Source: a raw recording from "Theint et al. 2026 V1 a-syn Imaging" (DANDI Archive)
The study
Lewy body dementias involve alpha-synuclein aggregates in cortical neurons and impaired visual perception. The authors injected primary visual cortex (V1) of Thy1-jRGECO1a mice with alpha-synuclein pre-formed fibrils, which seed aggregates, or a control solution, and imaged the awake mice through a cranial window over the following months.

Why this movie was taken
The collection samples spontaneous and visually evoked activity. Here mouse 408, awake and head-fixed, views gratings 6 months after injection; fibril or control is not stated. Two-photon imaging, upper layers of V1. jRGECO1a is a red calcium indicator that brightens in neurons and their processes when they fire; it does not report aggregates. Left: fluorescence, fixed contrast. Right: same field, rise above each pixel's 30th percentile (dF/F, 0 to +71%); faint flickering grain is photon noise. By protocol, gratings drifting in one of 8 directions were shown for 1 s with 3 s of gray between; onsets and directions are not in the file. Excerpt of 150 frames, 0 to 59.6 s, each averaging four raw frames (0.4 s). Frames were aligned and smoothed; motion in depth remains. Pixels 1.1 µm; orientation may be rotated or mirrored.

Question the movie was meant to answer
Which neurons and processes change in fluorescence while gratings are shown, when, and how strongly?

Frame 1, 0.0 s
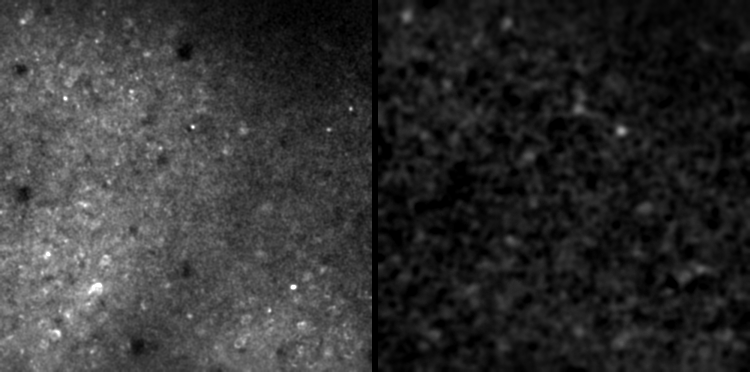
These are excitatory neurons of upper-layer V1, mostly pyramidal cells in Thy1 lines, embedded in a dense neuropil of dendrites and axons. When a cell spikes, voltage-gated channels admit calcium, which binds jRGECO1a and brightens it. In V1 of Thy1-jRGECO1a lines the signal halves within about 0.11–0.18 s after the last response peak (PMC6181368), so each 0.4 s frame mostly reports firing within or just before it. In healthy mouse V1, many such neurons prefer particular orientations or drift directions, so each grating should recruit a sparse, changing subset, with locomotion and arousal scaling the response. Seeded alpha-synuclein could disturb this recruitment, but this mouse's treatment is unknown.

At this moment the somata are nearly quiet, while the neuropil sits a few percent above its baseline, so the tissue as a whole is not at rest. Neuropil supplies most of the resting fluorescence, and a few somata show as rings around dim nuclei, where the indicator is largely excluded. Round dark gaps are probably blood vessels crossing the plane, and the dark corner is probably shadowed by a surface vessel. The brightest small puncta do not stand out in dF/F, so they are steady for now, perhaps indicator accumulated in lysosomes, as described for these mice (PMC6181368), or autofluorescence. One small, soma-sized spot is modestly above baseline, with a few fainter ones; nothing suggests a strong somatic response, and the close-up region holds only weak signals near the noise.

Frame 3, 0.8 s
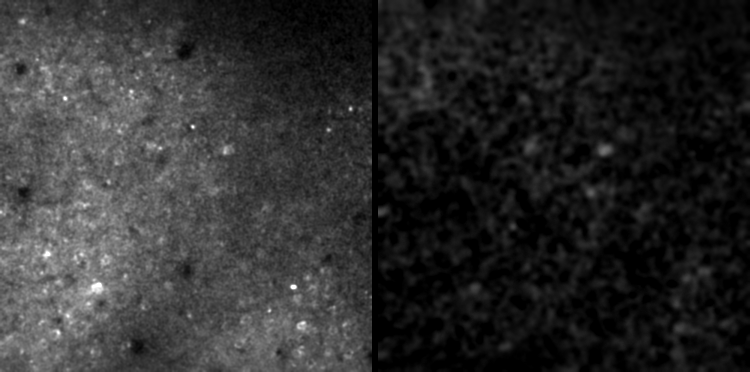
The network remains almost quiet, with activity limited to scattered, weak single cells. The neuropil eases from about 6% to 4% above baseline, as if the tail of earlier activity were clearing. The soma-sized spot that was modestly raised at the start is gone by 0.4 s. By 0.8 s a different soma-sized structure a few cell diameters away has brightened, both in raw fluorescence and in dF/F, while most neighbours stay near baseline. If this is calcium, that neuron probably fired a spike or short burst in the last few hundred milliseconds, and the first cell's signal was decaying as calcium was pumped out and unbound from jRGECO1a.

Neither change is secure yet, because both are weak and last about one frame. The vessels, bright puncta and inactive tissue keep their pattern, so I see no sign of a shift in depth, though a small one could still alter such faint cells. The neuropil, which pools many dendrites and axons, shows no broad rise. This fits the gray interval or sparse spontaneous firing better than a strong, shared grating response, although a weak or very selective one would look similar.

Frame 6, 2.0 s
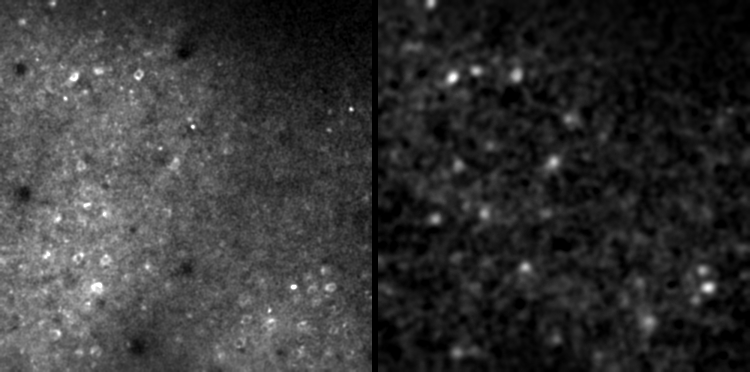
V1 has moved from near silence to a brief, sparse population response. By 1.2 s, several somata in two separated clusters brighten and the neuropil jumps from about 4% to 11% above baseline across the field. At 1.6 s more neurons join, including a row of three that brighten by 54 to 71% or more, and the neuropil is at its highest, near 16%. By 2.0 s the neuropil has fallen back to about 7%, while the row and several other scattered somata stay bright.

The active cells show bright cytoplasmic rings around dim nuclei, as expected for spike-driven calcium in the soma. Membership also changes: the strongest early soma has faded by 2.0 s, while a neighbour of the early responders in the other cluster becomes brighter. Neurons are therefore firing at different times or for different durations.

The neuropil rise probably pools activity in many axons and dendrites. In other V1 recordings such pooled signals answer gratings more reliably than single somata do (PMC5519560). A grating beginning near 1 s could drive this, but a spontaneous or arousal-linked event could too; recurrence about every 4 s would favour vision. Slight movement in depth cannot be excluded, though it is less likely to explain the staggered recruitment.

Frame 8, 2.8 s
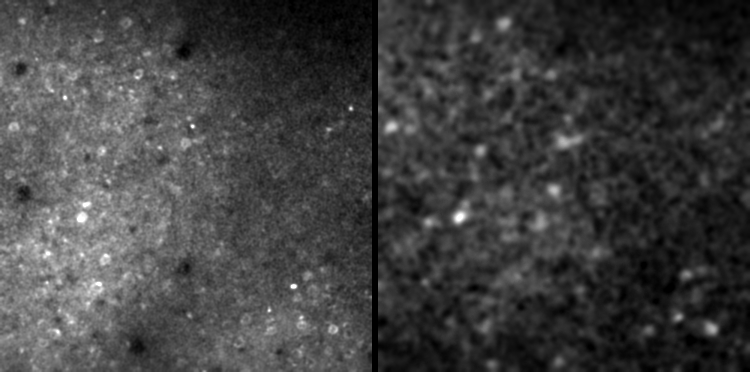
The active ensemble has turned over rather than simply dying away. Two cells of the row of three fade by 2.4 s while the third brightens again, then loses about half its signal by 2.8 s and almost merges with the raised neuropil around it. These drops over one or two frames fit calcium clearance after short bursts. A soma in the left cluster does the opposite: it appears at 2.4 s and is the strongest responder at 2.8 s, suggesting continued or renewed firing. Scattered cells, some near the field's edges, also brighten by 2.8 s, and the neuropil rises a second time, to about 12%, most clearly on the better-lit side.

This second, differently composed rise complicates a single 1 s grating response beginning near 1 s. It could be late or offset firing, or spontaneous or arousal-linked activity. Several rings newly appear in raw fluorescence as others vanish, which is what changing cytoplasmic calcium alone would produce. Inactive tissue keeps its pattern, so a change of depth is not needed, and it would account poorly for the left soma's stepwise brightening.

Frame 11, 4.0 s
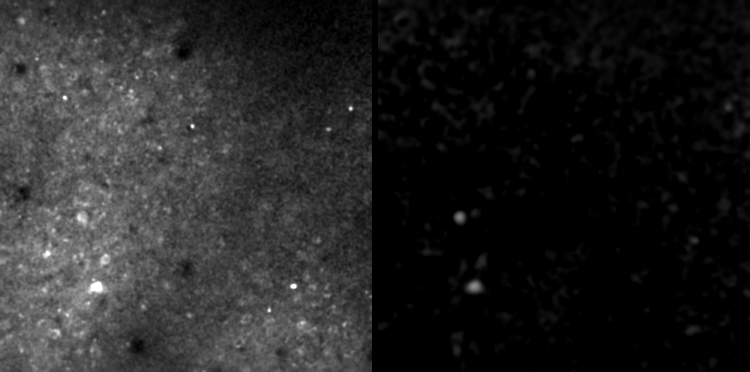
The V1 population falls silent apart from a few neurons in the left cluster. By 3.2 s the neuropil has lost most of its rise and the scattered somata, including the group near the far edge, have faded; by 4.0 s nearly all the tissue is at or below baseline. Losing the pooled signal of axons and dendrites points to a network-wide drop in firing, with calcium being cleared.

The remaining cells keep separate schedules. The leading soma dips at 3.2 s as a neighbour brightens, recovers at 3.6 s and weakens by 4.0 s, when another nearby soma becomes the strongest. This could be repeated, staggered bursting. Many rings visible at 2.8 s have vanished from raw fluorescence, as they should once cytoplasmic calcium falls. The vessels and inactive tissue look the same before and after, so no depth shift is evident, and the 0.4 s drop is slow enough for an indicator that halves in under 0.2 s in these mice (PMC6181368).

The quiet fits gray following a grating near 1 s, which predicts another response near 5 s, but equally fits the end of a spontaneous episode.

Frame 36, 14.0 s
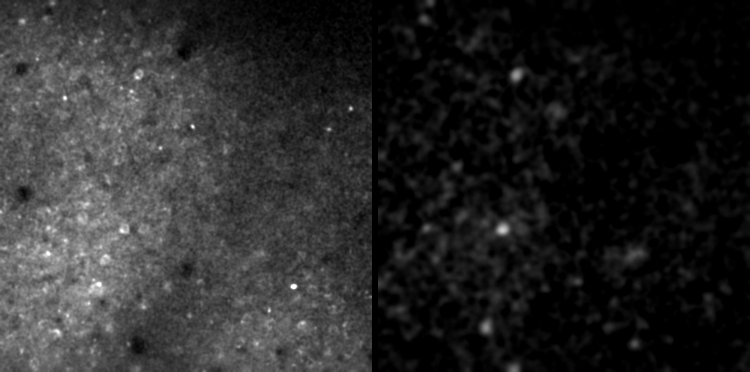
V1 has passed through two more population episodes and is starting a third, each recruiting a changing set of neurons. The first begins at 5.6 s, peaks near 6.4 s with the neuropil about 9% above baseline, and is gone by 8.8 s. The second begins at 10.0 s, peaks at 12.0 s near 10%, and has vanished by 13.2 s. Activity returns at 14.0 s. Rises at 5.6, 10.0 and 14.0 s lie about 4 s apart, as expected if the gratings drive them, and between them the field drops to baseline, as expected during gray.

Individual neurons are reused. One left-cluster soma is active early in both episodes, at 5.6 to 6.0 s and 10.0 to 10.8 s. The lower left-cluster soma active at 4.0 s brightens again at 12.0 s and becomes the strongest responder at 12.4 to 12.8 s while the neuropil collapses, then clears by 13.2 to 13.6 s. It therefore fires late, after most of the population. A soma nearer the upper edge is raised at 10.0, 11.2 and 14.0 s with dips between.

The spacing favours a visual origin, although three rises alone cannot prove it. Inactive tissue keeps its pattern through the rises and falls, so depth movement is unlikely to produce them.

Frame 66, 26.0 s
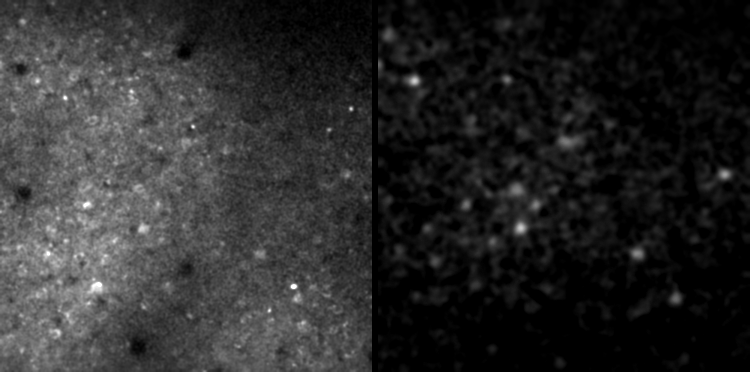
V1 keeps cycling between field-wide activity and silence about every 4 s. The rise that began at 14.0 s peaks at 15.2 s, with two somata very bright near the upper edge and in the left cluster, and is over by 17.2 s. A second begins abruptly at 18.4 s and decays to nothing by 20.8 to 21.6 s. A third begins at 22.0 s and does not fully subside. The neuropil reaches about 8% in each. This timing matches the grating cycle, so the pooled axons and dendrites are probably being driven by the stimulus.

Within the third rise, small groups of neighbouring neurons take turns. A tight trio and a soma beside it, the one active early in previous episodes, are bright at 22.0 s; that soma peaks at 22.4 s and has largely faded by 23.2 s. The large lower left-cluster soma then strengthens and stays bright from 23.6 through 25.6 s, probably through repeated firing. Two close neighbours join it only briefly, one at 24.4 s and the other most strongly at 24.8 s.

By 26.0 s all of these are near baseline and a scattered set of weaker cells has replaced them. Losing the large cell's signal within 0.4 s needs no special explanation, because jRGECO1a in these mice halves in under 0.2 s (PMC6181368). Turnover between cycles could reflect direction preference, but spontaneous variation fits too.

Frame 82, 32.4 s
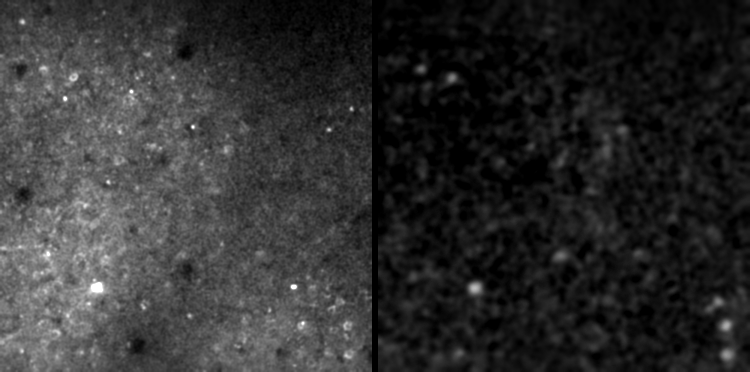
V1 has gone through its strongest episode since the opening seconds, then quiet, then a weaker return. It starts with single neurons: two well-separated somata toward the upper edge flare at 27.2 s, reach the display ceiling and stay bright through 27.6 s, with the first fading slowly to 28.8 s. The large lower left-cluster soma joins at 28.0 s. The neuropil follows, broadly raised to about 14% at 28.4 s and 13% at 28.8 s, then collapses by 29.6 s and stays low through 31.2 s. It rises again to about 8% at 32.0 s and is fading by 32.4 s.

This stretch breaks the earlier schedule. Earlier episodes began near 14, 18 and 22 s, but this peak falls where the quiet was expected and 30 to 31 s stays low. Arousal or a spontaneous event probably adds to, or outweighs, the visual drive here.

Single neurons follow their own schedules. During the quiet, one soma shows a bright ring around its dim nucleus at 31.2 s and is gone by 32.0 s, as after a short burst. A small group near one corner is bright at 28.4, 30.8 and 32.4 s, suggesting repeated firing at intervals shorter than the grating cycle. The large soma brightens again at 32.4 s. Faint thin processes near 28.8 and 32.4 s may be neurites carrying calcium or slightly in focus.

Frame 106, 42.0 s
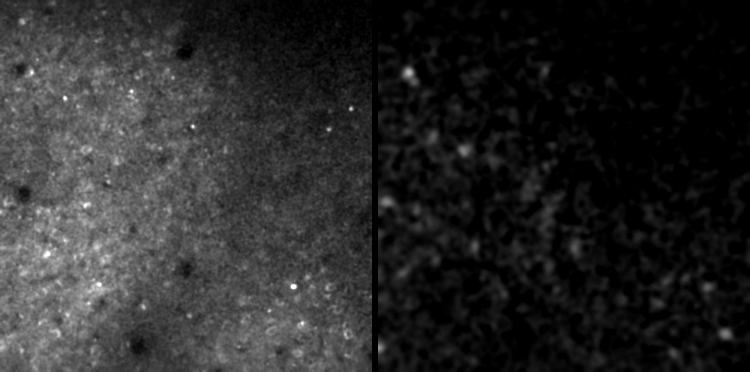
V1 has produced its strongest population episode so far, then fallen almost silent, and is starting to rise again. After silence at 33.2 to 33.6 s, a weak rise of 2 to 5% runs from 34.0 to 36.4 s, and the tissue is silent again until 37.6 s. At 38.0 s the neuropil jumps to about 10% and scattered somata light up. By 38.4 s a tight group of neighbouring neurons, not prominent at 32.4 s, is strongly active. The peak comes at 38.8 s: the neuropil reaches about 17%, and the brightest somata, some in the tight group and others far from it, reach the display ceiling. Some remain raised at 39.2 s, including one several cell diameters from the group that then fades through 39.6 to 40.0 s. Such co-activity suggests shared input.

The neuropil rises again to about 7% at 40.0 to 40.4 s, recruiting few somata, then everything drops to baseline by 40.8 s. The vessels and inactive tissue do not change with that drop, and 0.4 s is enough for this indicator to clear, so it probably reflects a shared stop in firing. At 42.0 s a few different somata and the better-lit neuropil recover.

Rises at 34.0, 38.0 and 42.0 s are 4 s apart and continue the series seen before 26 s, which supports visual drive. The second, soma-poor rise at 40 s does not fit a brief onset response and could be late, offset or arousal-linked activity.

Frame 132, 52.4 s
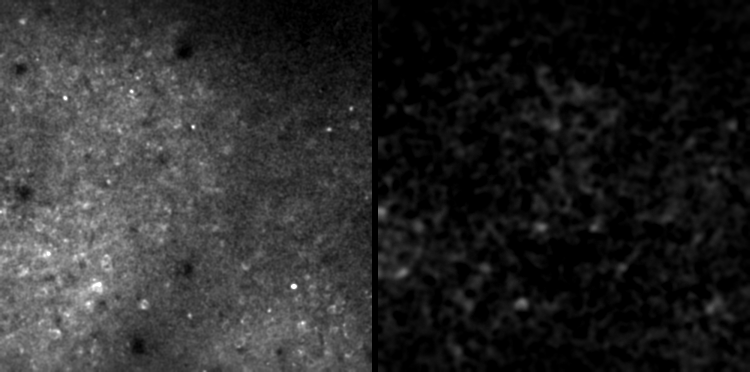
V1 has passed through three population episodes separated by quiet. The rise beginning at 42.0 s peaks at 42.8 s, when the neuropil is about 9% above baseline and many left-cluster cells are bright; the large lower left-cluster soma brightens late, at 44.0 to 44.8 s, and by 45.2 s the field is silent. A second rise begins near 46.4 s, peaks at 47.6 s near 9% and is gone by 48.0 to 48.8 s. The third begins at 49.2 s. Scattered somata are up by 49.6 s, including the upper-left one active at 42.0 s, and the neuropil is highest at 50.4 s.

The strongest somatic responses of the third episode come at 50.4 s, when two touching somata, another nearby and a group at the lower edge light up. The touching somata and their neighbour rise sharply, then decline in place through 50.8 and 51.2 s and are gone by 52.0 s. This fast rise and slower decline is what a spike burst with some continued firing should produce. The upper-left soma halves between 49.6 and 50.0 s as others take over, which clearance in this indicator can explain without movement in depth.

Rises near 42.0, 46.4 and 49.2 s are 3 to 4.5 s apart, close to the grating cycle, and they continue the timing of the rises at 34.0 and 38.0 s. A visual origin is therefore likely for the shared activity, though onsets are not recorded.

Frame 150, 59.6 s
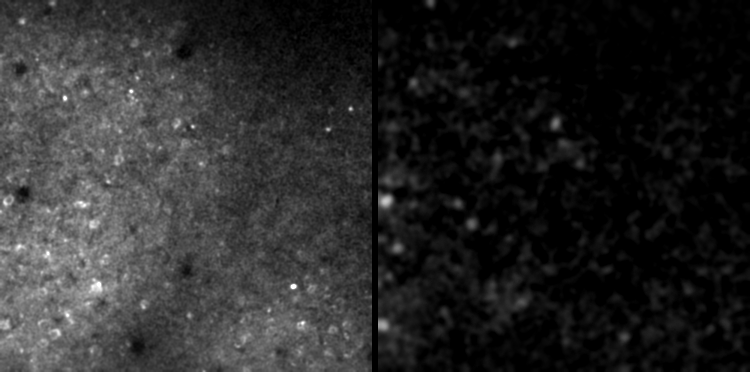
V1 has gone through two more sparse population episodes separated by a field-wide low, and ends with a changing set of active neurons. After near silence from 52.8 to 54.0 s, activity begins at 54.4 s and peaks at 55.2 s, when several somata near the upper edge and others toward a lower corner reach or approach the display ceiling over neuropil raised by about 7%. Many are still bright at 55.6 s, and nearly all are lost by 56.0 s. That is fast but possible for calcium clearance in this indicator, and the surrounding structures do not change. As the rest falls, the large lower left-cluster soma rises instead, is brightest at 56.4 s and has cleared by 57.2 s, repeating its late firing.

Activity returns at 58.0 s. Neurons in the lower-left corner jump to the strongest responses of this episode, hold through 58.4 s and have largely faded by 59.2 s; the one at the edge is still raised at 59.6 s. This fits spike bursts followed by calcium clearance. Other cells take over, first near the lower right edge, then along the left.

The two episodes begin 3.6 s apart, close to the grating cycle, so gratings could drive both; arousal or spontaneous firing may still shape which cells join.

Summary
Spiking admits calcium that brightens jRGECO1a in excitatory neurons of upper-layer V1. Only a sparse, changing subset of somata fires at any time, while the neuropil pools many axons and dendrites. Both alternate between activity and near silence about every 4 s. Field-wide rises began near 1.2, 5.6, 10.0, 14.0, 18.4, 22.0, 34.0, 38.0, 42.0, 46.4, 49.2, 54.4 and 58.0 s, with lows such as 4.8–5.2, 13.2, 21.2, 33.2, 37.2, 41.2, 45.2, 53.2 and 57.2 s. The exception is roughly 23–31 s, when activity was prolonged and peaked off schedule at 28.4 s. The largest episodes were at 1.6, 28.4 and 38.8 s. Membership differed each time, although some neurons were reused: a soma near the upper edge was active at 1.6–2.4, 10.0–12.0 and 14.0 s, and one at the left edge at 42.0 and 59.6 s. Somatic signals typically fell by half or more within 0.4 s of their peak, as expected for calcium clearance. Vessels, puncta and inactive tissue kept their pattern, so large depth shifts are unlikely, though small ones remain possible.

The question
Partly answered. The movie shows which structures change and when: scattered somata, the strongest exceeding the +71% top of the dF/F display, and the neuropil, which reached at most about 17%. Field fluorescence has a sharp 4.0 s rhythm, swinging by about 10%, and somatic peaks cluster at the same phase. The spontaneous recording from another mouse, before a black screen, lacks this rhythm, so the gratings probably drive much of the shared activity. The swing scales with local fluorescence, which argues against stray monitor light. Visually driven blood-volume changes, which dim even GFP in V1 during gratings (PMC12119086), could contribute to the lows. Individual trials cannot be assigned to a direction, because onsets and directions are missing. It also remains unclear whether firing occurs during the grating or after it. Direction tuning and any effect of alpha-synuclein cannot be judged.

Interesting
1. Neurons lock to different phases of the cycle. A left-cluster soma fires as the population rises, near 6, 10.4, 14.8, 22.4, 34, 38.8 and 42.8 s. The large soma below it brightens near 4, 12.4, 19.6, 24–25.6, 28, 32.4, 35.6, 44.4 and 56.4 s, usually 1 to 2 s after the population peak, as surrounding tissue dims; 46.4 s is an exception. It skips cycles near 8, 40, 48 and 52 s. It may respond late or to stimulus offset, for some directions. Confidence is moderate for the timing, low for the cause. Test against stimulus logs.

2. A neighbour of the large soma brightens at 18.4 and 24.8 s, and more weakly at 12.0, 22.4 and 50.4 s. It could reflect direction preference, a change in local excitability, or focus. Confidence is low; repeated trials with pupil and running records would separate these.

3. The brightest puncta stay in place from 0 to 59.6 s without following the 4 s rhythm. They are probably lysosomal indicator, known in these mice (PMC6181368), or autofluorescent lipofuscin. Confidence is high that they are steady, low on identity. Test with spectral imaging and, after fixation, LAMP1 and phospho-synuclein staining in both treatment groups.

